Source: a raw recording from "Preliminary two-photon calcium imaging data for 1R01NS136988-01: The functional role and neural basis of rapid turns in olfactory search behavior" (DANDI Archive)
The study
The authors image left and right GLNO neurons in tethered flying Drosophila during mechanical or visual stimulation simulating rotation at different speeds. GLNO neurons relay self-motion information through the paired noduli to the compass (EPG) neurons, which track heading. The study asks how mechanosensation contributes to estimating self-rotation during rapid flight turns.

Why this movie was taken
It is one of many recordings in the collection, from a visual yaw motion session; nobody chose it for what it shows. The fly is a 3-day-old female (sub-23; UAS-GCaMP7f;UAS-tdTomato x Gal4-R76E11). The two noduli lie one above the other; which is the fly's left is not stated. Left panel: GCaMP7f, brighter with calcium. Right panel: tdTomato, an activity-independent reference, same field. The file's channel labels appear swapped, so channels were assigned from their dynamics. The clip is an excerpt of 59.69 s, 157 frames, each averaging 6 raw frames (about 0.38 s). Background was subtracted and the image smoothed; contrast is fixed separately for each panel. Motion and bleaching were not corrected. Stimulus times, wing movements and scale are not given; the picture may be rotated or mirrored.

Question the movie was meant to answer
Does GCaMP signal in the two noduli change during a visual yaw session, and how do the two sides compare with each other and with the tdTomato reference?

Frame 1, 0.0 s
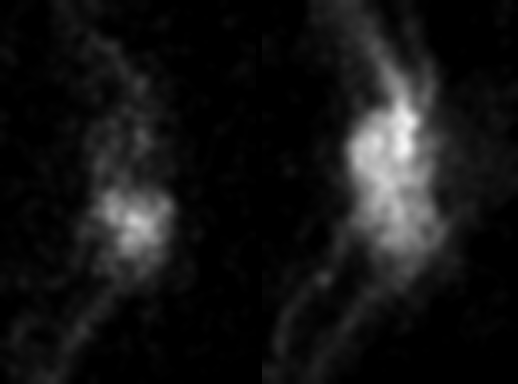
GLNO neurons carry self-motion signals from the gall and lateral accessory lobe to the noduli, a pair of small central-complex neuropils. From other work, their terminals there contact PEN neurons (PMC9477501), which shift the activity bump of the EPG compass neurons when the fly turns (PMC5440168). A left-right difference in GLNO drive could therefore tell the compass which way, and perhaps how fast, the fly is rotating. This session probes whether visual yaw motion changes that balance.

At the start the two sides are unequal: the lower nodulus has high GLNO calcium, with GCaMP7f brightest in patches of its core, while the upper one is dim, at about a third of that level. tdTomato fills both noduli and is, if anything, stronger in the upper, so missing or out-of-focus terminals do not explain its low GCaMP. The patchiness probably reflects clustered terminals and varicosities. Thin neurites run from both ends of the pair, the likely paths of GLNO axons, and they carry only weak GCaMP signal.

The lower side's lead may be an ongoing rotation signal, a lasting difference in resting calcium, or unequal GCaMP expression. A single frame cannot separate these; a reversal of the balance over time, with tdTomato steady, would favour activity.

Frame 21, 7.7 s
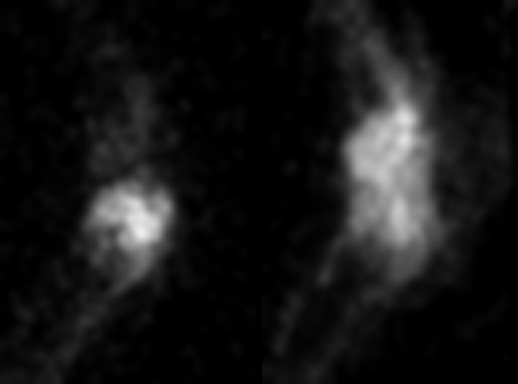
The GLNO terminals are changing their calcium on both sides, not holding a fixed glow. Lower GCaMP7f climbs modestly over the first few seconds and stays high, with a momentary dip at 1.9 s that tdTomato shares, so probably movement. From 5.0 s the upper terminals join in: their GCaMP nearly triples by 5.7 s, while the lower side stays active, and has largely gone by 6.5 s. As they fade, the lower side surges for about one frame to its highest level, then settles by 7.7 s back near its earlier plateau.

tdTomato changes far less on both sides, so bursts of firing that let calcium into the terminals are the likeliest cause. Fast calcium clearance and GCaMP7f kinetics fit falls within a second.

The upper burst shows that its terminals contain responsive GCaMP, so unequal expression cannot be the whole reason for its low start. Overlapping activity also means that drive to one nodulus need not silence the other. The lower surge then widens the imbalance, as a one-directional rotation drive would, but without stimulus times it could equally reflect spontaneous or flight-related activity.

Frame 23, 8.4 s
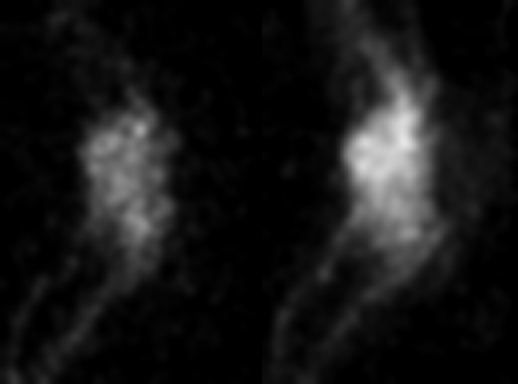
The GLNO population has abruptly lost its one-sided state: calcium falls in the lower nodulus as it rises in the upper. The lower terminals are still strongly active at 8.0 s, with GCaMP7f concentrated in a few bright patches, and the upper side is faint. By 8.4 s the two are nearly equal at an intermediate level, so the switch takes about one frame. tdTomato brightens only modestly in the upper nodulus, too little to explain its GCaMP rise; slight refocusing probably sharpens the neurites in both channels.

The opposite changes suggest that drive shifted between the left and right GLNO neurons, perhaps by release of inhibition on one side and its onset on the other. A stopped or reversing yaw signal could do this, but stimulus timing is unknown. The upper terminals clearly contain responsive GCaMP, so the earlier imbalance was mostly activity, not expression. Equal drive would remove the directional bias reaching the PEN neurons; it is not yet a reversal.

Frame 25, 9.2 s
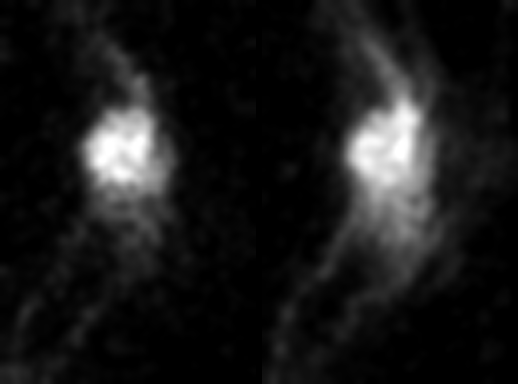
The GLNO pair has now completed the reversal: the upper nodulus carries the strong calcium signal and the lower is near its dim floor. Most of the swap occurs by 8.8 s, when GCaMP7f jumps across the upper terminals and collapses in the lower. By 9.2 s the upper core is brighter still while the lower stays faint, so the 8.4 s balance was a brief crossover rather than a stable state.

The upper nodulus also brightens in tdTomato, by less than a fifth and with similar patches, probably because some GCaMP light leaks into that channel. Such a leak would not add to the GCaMP signal, which rises about twofold over the same frames. The lower nodulus keeps most of its tdTomato as its GCaMP nearly vanishes, which favours a real loss of activity there.

Firing probably starts on one side as it stops on the other, with residual calcium cleared within about a second. Opposite-signed yaw input or mutual inhibition could do this. A reversed yaw direction would fit, but stimulus timing is unknown. PEN neurons would then receive the opposite left-right bias.

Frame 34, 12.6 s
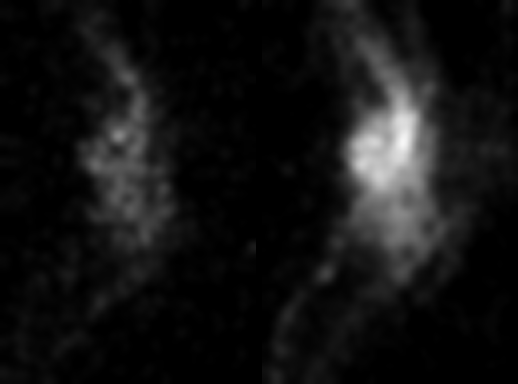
The GLNO pair has lost its one-sided drive, leaving both noduli at similarly low calcium instead of swinging back to the lower side. GCaMP7f in the upper terminals peaks near 9.6 s and then declines steadily, reaching half its peak by 11.5 s. After a slight recovery near 12 s it falls again, and the two sides are close at 12.6 s. tdTomato in the upper nodulus dims only modestly, so movement cannot explain most of the loss.

This decline takes about three seconds, whereas the lower side emptied within about one. Firing therefore probably tapered off, rather than stopping abruptly and leaving only calcium clearance. A slowing or ended yaw stimulus would fit, as would adaptation.

The lower side lifts faintly as the upper falls, but shows no strong rebound, so mutual inhibition alone does not explain the earlier swap; its activity probably needs its own excitation. The near-equal low state also suggests that its lead at the start was mainly activity. PEN neurons would now receive little left-right bias.

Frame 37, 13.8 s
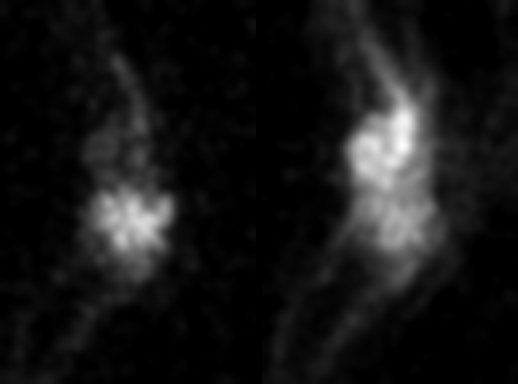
The GLNO neurons supplying the lower nodulus have switched on again, restoring the one-sided state seen at the start. Both sides are low at 13.0 s. GCaMP7f then lifts in one patch of the lower nodulus at 13.4 s and by 13.8 s fills its core with bright clusters, at about three times the quiet level, while the upper terminals stay dim. Rapid calcium entry during a burst of firing is the likely cause. tdTomato in the lower nodulus rises by about a third, probably in part because GCaMP light leaks into that channel, and is too small a change to explain the surge.

Unlike the swap near 8.4 s, this burst starts from a quiet, nearly balanced pair, though only about half a second after the upper side reached its low level. Because the upper side had been fading for three seconds without the lower switching on, fresh excitation of the lower side fits better than simple release from its partner's inhibition, although inhibition could still help keep the upper side quiet.

The lower-upper-lower sequence, with a short pause before the return, would fit alternating yaw directions or the fly's own turning attempts; without stimulus or wing records, these cannot be separated.

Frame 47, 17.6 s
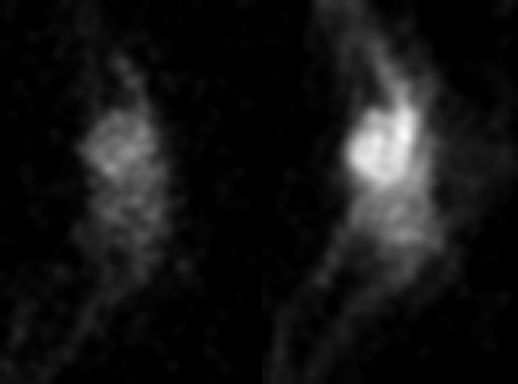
The GLNO pair is leaving its second lower-sided episode and shifting toward the upper side. The lower terminals stay active for about three seconds rather than firing one brief burst: their GCaMP7f dips at 14.5 s, recovers, peaks near 15.3 s in a few clusters, and is still at almost two thirds of that peak at 16.8 s. Repeated or sustained excitation is therefore likely, since calcium from a single burst should have cleared sooner.

The handover falls between 16.8 and 17.2 s. The upper side is still dim at 16.8 s; one frame later the lower has dropped to its quiet level and the upper has begun to lift, so they are nearly level. By 17.6 s the upper terminals lead clearly, at a moderate level. tdTomato brightens only slightly in the upper nodulus, which movement or leaked GCaMP light could produce.

The lower decline leads the upper rise by no more than about one frame, so this interval cannot tell release from inhibition from a change in yaw drive that acts on both sides. The upper side is still well below the strength it reached in its first bout, so the reversal is not yet complete.

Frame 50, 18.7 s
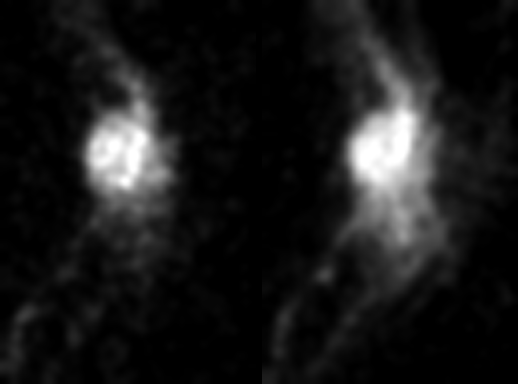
The GLNO pair has completed its second reversal, with the upper side now strongly active and the lower one nearly silent. GCaMP7f in the upper terminals rises at 18.0 s, led by one bright patch, then jumps across the core by 18.4 s and stays high at 18.7 s. The lower side had already dropped and stays near its floor throughout. tdTomato brightens by little more than a tenth in the upper nodulus and persists in the lower, so refocusing cannot explain a doubling of upper GCaMP.

Firing in the upper-side GLNO neurons probably built up over about a second, with its sharpest increase around 18.2 s; the first patch perhaps marks a varicosity that loads early. GCaMP also brightens in the neurite entering the upper nodulus, more than its tdTomato does, which fits calcium entering the axon during spiking.

The upper onset comes about 10 s after the first one. That repeat suggests reproducible opposed drive, such as alternating yaw, but two onsets cannot establish a rhythm or exclude the fly's own turning attempts.

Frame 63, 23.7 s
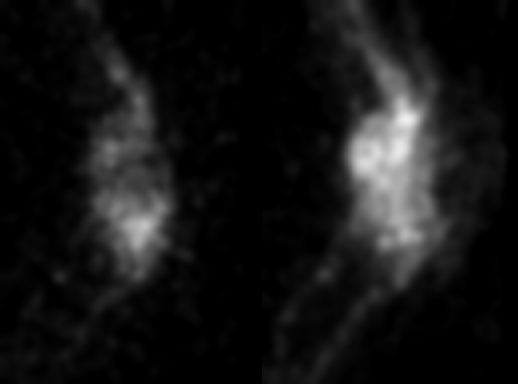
The GLNO pair has switched back toward the lower side after the upper neurons stayed active for about five seconds. Upper GCaMP7f sags to roughly half near 20.7 s, recovers by 21.4 s, peaks at 21.8 s and is still high at 23.0 s, so firing was probably renewed or modulated rather than confined to one burst. The lower side stays faint during that sag: a brief loss of upper drive is not enough to switch its partner on.

One of the two thin neurites below the pair also carries raised GCaMP while the upper side is active, and the other darkens. It appears to pass alongside the lower nodulus to the upper one, so it probably belongs to the upper side's neurons.

The sides cross near 23.5 s, and by 23.7 s the upper terminals have fallen to a low level and the lower ones have risen to a moderate one. tdTomato follows in the same directions but changes far less, so the swap is mainly calcium.

Unlike the first return, no quiet pause is evident. Lower onsets are now about 10 s apart, like the upper ones, which strengthens the case for alternating yaw drive, though self-generated turning remains possible. PEN neurons would again receive the opposite bias.

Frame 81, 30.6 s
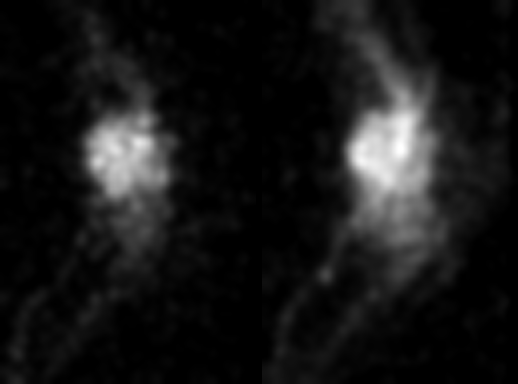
The GLNO pair has finished another lower-sided episode and reversed to the upper side for the third time. The lower side's start was interrupted: GCaMP7f rises further at 24.1 s, sags at 24.5–24.9 s, then jumps to a strong level by 25.3 s. tdTomato falls too during the sag and again at 27.2 s, when the picture blurs, so movement accounts for some of both dips and the drive may have been more continuous than it looks. The lower terminals otherwise stay heavily loaded until 29.1 s; at 28.3 s GCaMP7f also brightens in their neurite more than tdTomato does, consistent with spiking along the axon.

By 29.5 s the lower side has fallen to about half while the upper is still dim. The upper leads weakly from 29.8 s and is strongly active by 30.6 s. tdTomato there brightens only modestly. Decline again precedes the opposite rise, by about one frame, fitting a change in yaw drive or release from inhibition. Strong onsets are now roughly 10–12 s apart on each side: a repeated alternation, but not a precise clock, so self-generated turning remains possible.

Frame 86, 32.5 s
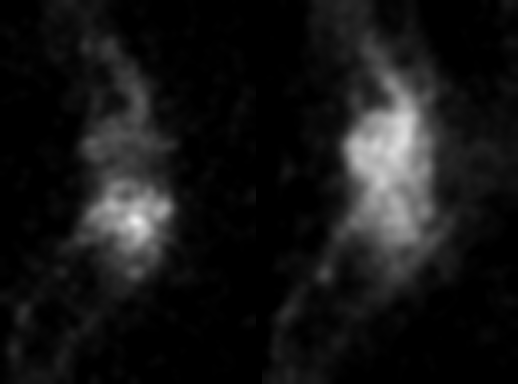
The GLNO pair has switched back to the lower side after an unusually short upper-sided episode. The upper terminals hold high GCaMP7f from 30.6 to 31.8 s, fall to about two thirds by 32.1 s as the lower side faintly lifts, and are dim by 32.5 s, when the lower terminals are brightly clustered. Upper firing therefore probably stopped abruptly near 32 s, while a burst loaded the lower terminals with calcium. tdTomato shifts slightly in the same directions, probably with some GCaMP light leaking into it, but the upper GCaMP loss is much larger.

This upper bout lasts roughly two seconds, against about five for the previous one, so simple adaptation is unlikely to have ended it. With no quiet pause, the swap fits reversed yaw drive or mutual inhibition. The lower side returns only about 7 s after its strong rise at 25.3 s, which weakens the earlier 10–12 s spacing: irregular yaw reversals or the fly's own turning attempts now fit better than a fixed cycle.

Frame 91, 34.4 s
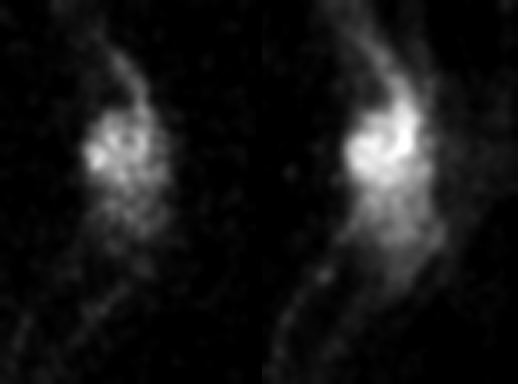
The GLNO pair is shifting to the upper side again after only a short lower-sided bout. The lower terminals keep strong, clustered GCaMP7f from 32.5 to 33.3 s, then lose about a third of it by 33.7 s as the upper side lifts. The upper leads modestly at 34.1 s and more than twofold at 34.4 s, while the lower nears its quiet level. tdTomato also brightens in the upper nodulus, probably in part from leaked GCaMP light, and weakens slightly in the lower; the GCaMP changes on both sides are much larger.

Lower firing probably stopped or slowed near 33.5 s, with calcium clearing while upper drive built up. Falling lower and rising upper calcium overlap across about two frames, much as at the previous upper onset near 29.8 s, so the two sides hand over directly.

Successive bouts of about two seconds and just over one make slow adaptation an unlikely cause. Faster yaw reversals or the fly's own turning attempts fit better, with PEN neurons receiving a rapidly changing bias.

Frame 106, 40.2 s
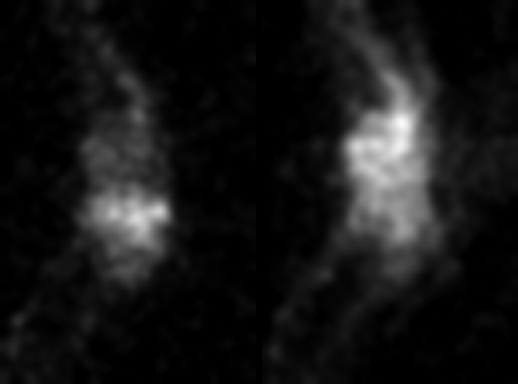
The upper GLNO neurons fire in two separate bouts before the lower side takes over. The upper lead at 34.4 s holds at a moderate level to about 35.5 s, then both noduli are dim at 36.3 s. tdTomato stays bright in the upper nodulus, so this is a real calcium loss, probably a lapse in firing.

The lull is not silent. Between 36.7 and 37.5 s weak lifts swap sides almost frame by frame, lower then upper then lower, and by 37.8 s the two are level. Brief, weak turning signals of opposite sign could do this, though each lift lasts about one frame.

The upper terminals are strongly active by 38.3 s, peak at 38.6 s and decline from 39.0 s. By 40.2 s they are low and the lower core is full of bright clusters. tdTomato changes in the same directions but much less.

The upper side thus recovers with only a weak lower lift in between, so a full lower bout is not needed to restart it. Changing external or self-motion drive fits better than an internal flip-flop between the two sides; a pause in yaw or turning could explain the low state.

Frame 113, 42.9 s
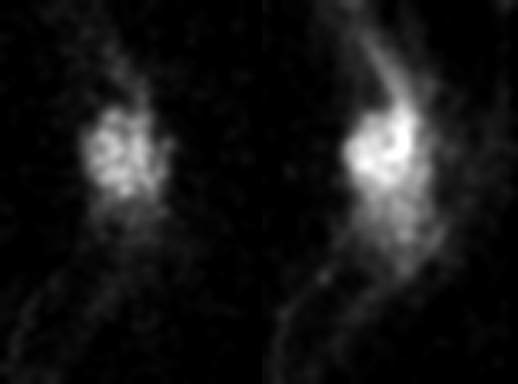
The GLNO pair passes through a brief quiet state and then reverses again, this time to the upper side. The lower terminals hold strong, clustered GCaMP7f until 40.9 s, begin to fade at 41.3 s and are low by 42.1 s. Both noduli stay dim and nearly matched at 42.5 s, before calcium jumps across the upper core by 42.9 s. tdTomato brightens by about a tenth above and hardly changes below, too little to produce the step.

One lower neurite carries raised GCaMP at 40.9–41.3 s and fades by 42.9 s while its tdTomato persists, fitting axonal spiking that stops with the bout.

Because calcium clearance lags firing, lower spiking probably ended about a second or more before the upper surge. Immediate release from inhibition therefore fits poorly; the upper neurons probably needed fresh excitation, as the lower ones did at 13.8 s. A pause between opposite yaw movements, or between the fly's own turning attempts, could supply it.

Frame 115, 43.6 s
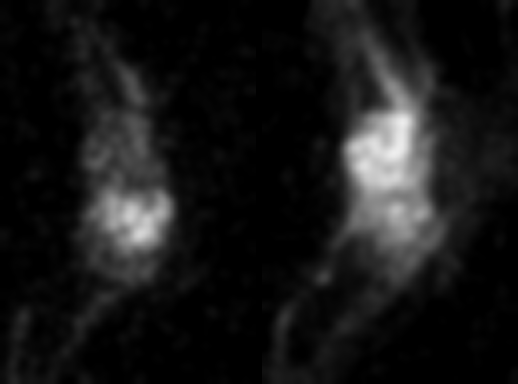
The GLNO pair flips back to the lower side after the briefest strong upper bout so far, under about a second. GCaMP7f in the upper terminals is still high at 43.2 s, when a few patches of the lower core begin to lift. By 43.6 s the upper side has dropped to a dim remnant and the lower core is filled with bright clusters. tdTomato dims slightly above and brightens somewhat below, probably in part from leaked GCaMP light, but far too little to produce the swap.

Upper firing probably stopped near 43.2 s, leaving residual calcium to clear at close to the sensor's own speed, while a burst loaded the lower terminals. Because the lower lift overlaps with high upper calcium, this is a direct handover, unlike the quiet gap before the upper onset. GCaMP also returns to a lower neurite, perhaps from renewed axonal spiking.

Such a short bout would fit a brief turning attempt or rapid yaw reversal, and the bias reaching PEN neurons could flip within half a second.

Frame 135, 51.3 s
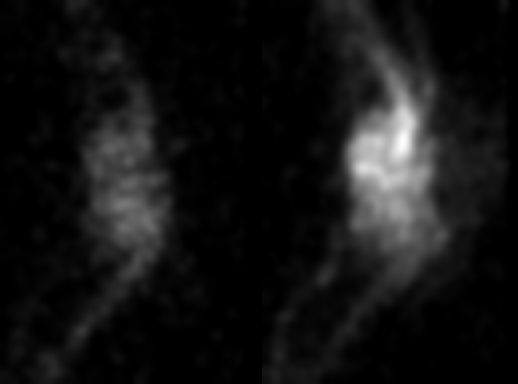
The GLNO pair ends this interval in a quiet, nearly balanced state, after two lower-sided bouts with no strong upper bout between them. The first bout is long: lower GCaMP7f stays high from 43.6 s to about 48 s. From 46.3 to 47.4 s the upper terminals are active too, at a moderate level, and lower calcium sags; at 47.8 s the lower side rebounds as the upper drops. Such overlap argues against strict mutual exclusion. Both sides are low by 48.6 s, and the upper leads briefly and weakly at 49.0 s. The lower terminals are strongly active again at 50.1 s, and by 51.3 s both are low. tdTomato changes far less than GCaMP, so lower firing probably stopped, started and stopped again. A full upper bout is therefore not required between two lower ones.

Upper calcium is lower during the strong lower bout at 50.1 s than in the low states at 48.6 and 51.3 s. The upper neurons may have modest resting activity that is suppressed during lower-side drive, by inhibition or opposite-direction yaw input, although the low states may also contain weak upper firing. Repeated same-direction yaw or turning attempts with pauses would fit.

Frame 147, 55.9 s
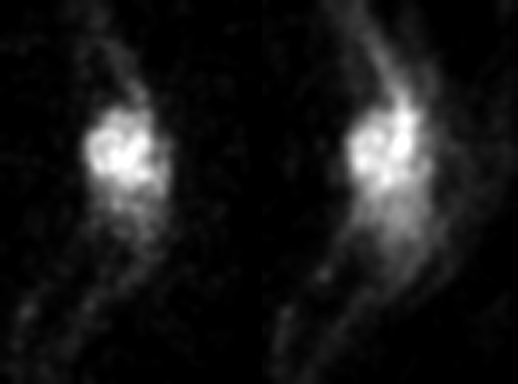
The GLNO pair builds a third lower-sided bout in a row, then flips to a strong upper-sided state. A weak upper lead at 51.7–52.0 s fades first, leaving both noduli low and balanced at 52.4 s. Lower GCaMP7f lifts at 52.8 s, grows through 53.6 s, concentrates in one intense patch at 54.3 s and spreads across the core by 55.1 s. Blurred tdTomato at 52.8–53.6 s may soften the early rise, but this onset is slower than the one at 13.8 s, so firing probably ramped up, as with gradually strengthening yaw drive or turning effort.

Upper calcium at 55.1 s is slightly below its 52.4 s level, which weakly fits suppression of resting activity during lower-side drive. By 55.9 s the upper terminals are intensely active and the lower ones have lost most of their signal, with the two nearly level in between at 55.5 s. tdTomato brightens above by about a fifth, probably mostly leaked GCaMP light, against a more than fourfold GCaMP rise, and lower tdTomato persists. This is a direct handover, reversing the bias to PEN neurons within 0.8 s.

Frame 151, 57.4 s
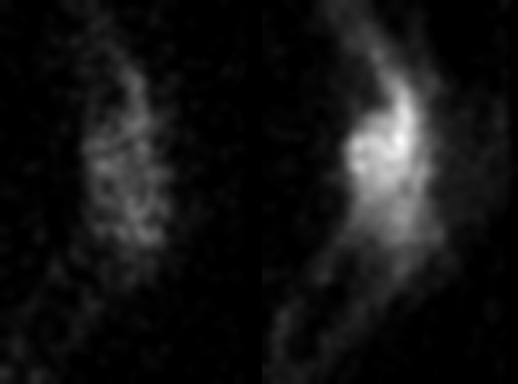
The upper GLNO neurons stop firing after a strong bout of roughly one second, and the pair falls back to a low, balanced state. Upper GCaMP7f stays intense through 56.2 s, starts to ease at 56.6 s, has lost nearly half by 57.0 s and about two thirds by 57.4 s, when the two sides match. Firing probably ended or dropped sharply near 56.5 s, leaving calcium clearance and sensor decay to set the fall. Upper tdTomato dims by only about 15%, so focus contributed little to the surge at 55.9 s or to this loss.

Lower calcium settles to its usual quiet level by 56.6–57.0 s and recovers slightly as the upper side empties. It does not sink below the balanced level seen at 52.4 s, so this bout gives no evidence that resting activity on the lower side is suppressed while its partner is driven. The small lift is not a lower-sided bout, so release alone again fails to trigger one, at least yet. A pause in yaw or turning effort would fit.

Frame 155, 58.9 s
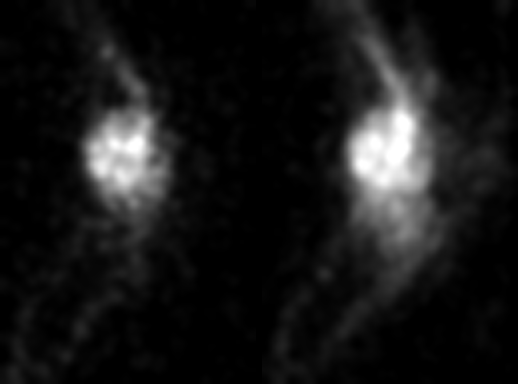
The upper GLNO neurons fire again from a quiet state, giving two strong upper bouts in a row with only a weak lower response between them. The lower lift noted at 57.4 s peaks as one modest patch at 57.8 s and still leads at 58.2 s, while the upper terminals dim to their floor; it has faded by 58.5 s, when the two sides match again. Lower drive was therefore probably brief or weak. By 58.9 s GCaMP7f fills the upper core with bright clusters as the lower side drops to a low level.

Upper tdTomato brightens too, by under a fifth, probably from GCaMP light leaking into that channel; upper GCaMP nearly triples, and lower tdTomato persists.

Because no strong lower bout ended just before this onset, the upper neurons probably received fresh excitation rather than simple release from inhibition. Opposed but non-obligatory alternation fits changing yaw or turning drive; without stimulus and wing records, this clip cannot say which.

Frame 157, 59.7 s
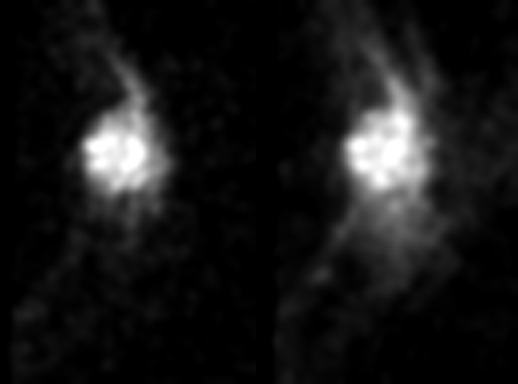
The upper GLNO neurons keep firing as the clip ends, and their bout strengthens rather than ending within a frame or two. GCaMP7f rises further across the upper terminals by 59.3 s and stays high at 59.7 s, with the brightest patches at the display limit, while the lower side sinks to its floor. Upper tdTomato barely changes, so this added rise is probably calcium. The neurite entering the upper nodulus also gains GCaMP while its tdTomato does not, which fits sustained spiking along the axon. Lower tdTomato dims by about a fifth as the picture shifts, so movement may account for part of that side's low signal.

Over the minute, calcium in the two noduli repeatedly rises and falls, mostly in opposition, with quiet gaps, occasional moderate co-activation and repeated same-side bouts, while tdTomato changes far less. Each side therefore probably receives its own drive, often with opposite sign to its partner's. Whether yaw stimuli or the fly's turning attempts set the timing cannot be read from these frames.

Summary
GLNO neurons bring self-motion signals to the paired noduli. In other work they contact PEN neurons there (PMC9477501), which move the EPG compass bump (PMC5440168), so a left-right difference in GLNO calcium could report turn direction. In this movie the active side changes repeatedly. The lower terminals are active first, joined by a brief upper burst at 5.7 s, and peak at 6.5 s; the pair swaps at 8.4–8.8 s. Upper activity tapers to a quiet, balanced state by 13.0 s. Lower bouts follow at 13.8–16.8, 23.7–29.1 (with brief dips, partly movement) and 32.5–33.3 s, with upper bouts at 18.0–23.0, 30.6–31.8 and, more moderately, 34.4–35.5 s. Later switching is less regular: the upper side fires at 38.3–39.4 s, the lower at 40.2–41.3 s, the upper briefly at 42.9–43.2 s, then the lower from 43.6 to about 48 s. The lower side is strongly active again near 50.1 and at 53.6–55.1 s, and the upper at 55.9–56.6 and 58.9–59.7 s. Firing probably starts and stops within a fraction of a second, with calcium lagging behind.

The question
The movie answers it partly. GCaMP signal changes several-fold in both noduli, over similar ranges, and mostly in opposite directions (r about −0.7). Opposition is not strict: both are low at 13.0 and 52.4 s, and both are raised at 5.7 and 46–47 s. tdTomato changes far less, but on each side it rises and falls with that side's GCaMP (r about 0.9). A broadly similar proportionality appears in three other recordings of the set, so GCaMP light probably leaks into that channel. It is therefore an imperfect reference, but the leak does not inflate the GCaMP peaks; display clipping slightly understates the tallest. Without stimulus times, the changes cannot be assigned to visual yaw from this clip alone.

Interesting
1. Stimulus timing may be shared. At matching times from the start of recording, a second session of this fly shows nearly the same side-switching from about 14 to 30 s of this clip (r about 0.9), then diverges. Two other flies agree only weakly with this clip, though the four recordings together agree more than chance. A common yaw schedule plus self-generated turning would fit. Confidence is moderate; stimulus and wing records, with darkness trials, would test it.

2. Alternation is not obligatory: the lower side fires in successive bouts from 43.6 to 55.1 s with only weak upper leads between, and the upper does so at 55.9 and 58.9 s. Each side probably needs its own excitation. The upper side sometimes dips slightly below its quiet level during lower bouts (50.1 and 55.1 s), but evidence for suppression is weak. Confidence is high for the pattern, low for its cause. Silencing one side while recording the other would test it.

3. Of the two neurites below the pair, one follows the lower nodulus, while the other brightens with the upper one (clearest at 18.7 and 21.8 s). It probably passes beside the lower nodulus to the upper. Confidence is moderate, since it is thin and dim; single-cell labelling would show whose process it is.

